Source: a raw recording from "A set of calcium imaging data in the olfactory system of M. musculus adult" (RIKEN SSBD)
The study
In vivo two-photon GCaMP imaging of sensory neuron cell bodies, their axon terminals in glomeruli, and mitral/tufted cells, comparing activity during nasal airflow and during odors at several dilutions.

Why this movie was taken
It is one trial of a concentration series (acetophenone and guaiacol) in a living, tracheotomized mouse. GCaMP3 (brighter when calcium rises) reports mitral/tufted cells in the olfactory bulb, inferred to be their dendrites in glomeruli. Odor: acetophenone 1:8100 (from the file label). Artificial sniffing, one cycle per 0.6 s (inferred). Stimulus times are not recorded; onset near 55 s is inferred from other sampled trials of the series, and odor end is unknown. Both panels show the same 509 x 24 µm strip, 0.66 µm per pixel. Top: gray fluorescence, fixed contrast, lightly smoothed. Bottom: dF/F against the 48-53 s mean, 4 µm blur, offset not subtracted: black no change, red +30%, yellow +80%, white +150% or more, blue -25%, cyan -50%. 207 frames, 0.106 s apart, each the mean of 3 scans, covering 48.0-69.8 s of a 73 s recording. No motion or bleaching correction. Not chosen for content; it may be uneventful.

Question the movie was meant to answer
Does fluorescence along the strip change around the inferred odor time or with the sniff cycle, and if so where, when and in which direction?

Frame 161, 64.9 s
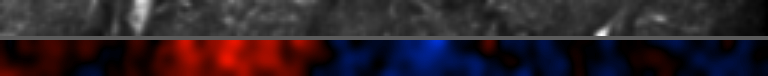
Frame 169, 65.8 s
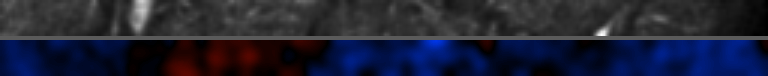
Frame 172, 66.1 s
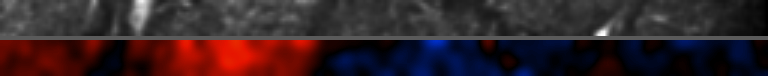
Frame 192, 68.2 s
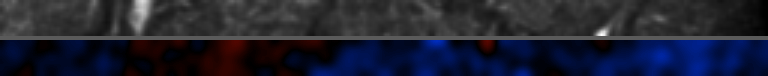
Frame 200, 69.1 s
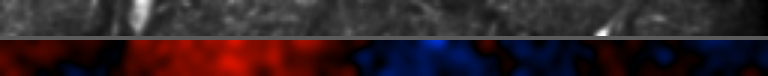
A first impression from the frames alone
Only one of two suppressed zones gains a larger airflow response afterwards. Seen: the zone next to the first core had its rhythm reduced but not abolished and began regaining it during the odor. After the odor its highs reach about 20% and remain large to the end. The far side was suppressed more completely, yet it returns to about its former swing. Inference: overshoot does not simply scale with suppression depth, which weakens a plain recovery-from-suppression account. A local cause may be needed, such as loss of tonic inhibition from the now quiet first core, residual odor, or plasticity of airflow input.

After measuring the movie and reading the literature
One bulb zone answers airflow more after odor
In all five trials examined from one strip in one living mouse, a patch of the olfactory bulb whose response to each cycle of nasal air was damped during an odor came back 24-74% larger and stayed so to the end of the movie, while another damped patch returned to about its normal strength or slightly less; the cause is untested.

Not testable here: blank trials, a calcium-insensitive marker, sensory-terminal imaging, manipulation of the core, other mice. What follows is one strip in one mouse, and its cause is untested.

Olfactory bulb glomeruli respond to each cycle of nasal air even without odor. In this trial two stretches of the strip are damped by acetophenone and then part. The zone beside the first odor-excited core swings by 27.8% per cycle against 18.5% before; the far zone returns to 16.2% against 16.1%. The near mean settles 18% above baseline, with peaks near 31%. The observation is right and its size understated.

It is present in 5 of 5 trials with two odors: near gain 1.24-1.74, far gain 0.83-1.05. Single post-odor cycles exceed the largest baseline cycle in 6-9 of 9 per trial. Gain fills the near zone and ends at the core's border.

Could processing have made it? The swing ratio does not depend on detector offset, and averaging three scans treats both zones alike. Shift is negligible and the adjoining core changes in the opposite direction. But much of the gain is proportional to the raised mean: 1.11-1.39 remains after dividing by it, and only 1.02-1.04 in two guaiacol trials if the offset is 0.05. The firm statement is a tonic rise with a larger swing; a gain beyond brightening is secure in 3 of 5.

The inference that overshoot does not follow suppression depth holds in the 2 acetophenone trials, where the far zone keeps 6-7% of its rhythm and the near zone 50-60%. In the 3 guaiacol trials the zones are damped more alike and the near mean falls more. Since the zones may be different glomeruli with their own rebound strength, recovery from suppression survives.

Loss of inhibition from the first core has support: the core loses over half of its airflow swing in 5/5 while the neighbor gains, and near swing passes its baseline maximum within 0.75 s of the core reaching baseline. Against it, in Acp300 the near mean rises about 2 s earlier, and core undershoot does not predict gain (n=5). Both events also follow odor end, so timing is not proof. Residual odor and plasticity are less likely.

Rebound after odor inhibition is known in single juxtaglomerular neurons (PMC3578271). What I did not find in print is a zone-specific increase of the airflow response after odor, paired with its loss next door. The probable source paper (Iwata et al. 2017, cited) could not be opened.

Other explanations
1. Release from tonic inhibition by the first core (about 30%; not exclusive of rebound).
For: the core's airflow swing falls to 0.33-0.48 and its mean goes below baseline in 5/5, and the zones abut. Near swing first exceeds its largest baseline cycle within 0.75 s of the core crossing baseline in 5/5 (4 slightly before, 1 after), while the far zone recovers its rhythm at 60.9-61.6 s, earlier than the core crossing in 5/5.
Against: in Acp300 the near mean exceeds baseline about 2 s before the core falls to baseline; core undershoot does not track gain (rho -0.2, p=0.75, n=5; too few to exclude it). Odor end drives both events, so timing alone is not causal.
2. Residual odor exciting the near zone (about 10%).
For: long-lasting; right-flank activity outlasts the odor in Gua100 and Gua300.
Against: odor lowers or leaves unchanged the near mean in 5/5 (-8.7 to -0.1%). Excitation by low dose with suppression by high dose is not excluded.
3. Plasticity of airflow input (about 5%).
Against: later-numbered trials start at 17-21%, well below the post-odor level. Slightly for: that baseline is lowest in the earliest-numbered trial (16.8, 18.5, 20.2, 21.2, 20.4%).
4. Optical or scaling artefact (about 5%).
For: much of the gain is proportional to the mean, nearly all of it in 2 of 5 trials at a 0.05 offset; post-against-base pixel slope 1.13-1.36.
Against: local, opposite in the adjoining core, negligible shift. The mean rise itself is not explained by it.
5. Session drift: not the main cause; the change is within each trial.

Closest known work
Nearest, PMC3578271 (opened at passages): mouse juxtaglomerular neurons; odor-inhibited cells resume firing at odor end, and in 4 of 7 spiking rebounds above the pre-odor level, with size varying between cells and trials. Same: overshoot after odor inhibition, not uniform. Left as new: the overshoot in mitral/tufted neuropil includes the airflow-locked swing, differs between two zones, and coincides with loss of airflow swing in the adjoining core.
PMC4219419 (opened at passages): mitral cells occasionally show off-responses; no airflow rhythm.
PMC6397952 (opened at passages): some mitral/tufted cells signal concentration decreases across sniffs; spikes.
PMC7378796 (opened at passages): sniff-locking without odor and its state dependence; no post-odor gain in the passages read.
PMC11908152 (opened at passages): suppressed mitral/tufted glomeruli and dose; the passages read do not treat the post-odor period.
PMC5719977 (opened): odor adaptation in mitral cells; no match for rebound or offset.
PMC4672005 (opened): mitral/tufted adaptation; no odor-offset rebound in the passages returned.
PMC4585128 (not opened, abstract opening only): reduced responses to later odor after prolonged odor, the opposite direction and not airflow.

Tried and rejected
Drift or focus: registration and image correlation show negligible change. Saturation and repeated frames: none. Baseline drift within a trial: near-zone halves agree within 1.6 points. Gain from one edge: present in all four quarters of the zone. Rebound scaling with suppression: not supported, n=5. Core undershoot as predictor: no relation, n=5. Phase: the near rhythm lags by 12-24 degrees after odor, but in acetophenone trials the far zone shifts almost as much, so not pursued. My first draft used the core's level during recovery as evidence against core release; one-cycle timing did not bear this out, so I withdrew it and raised that rival.

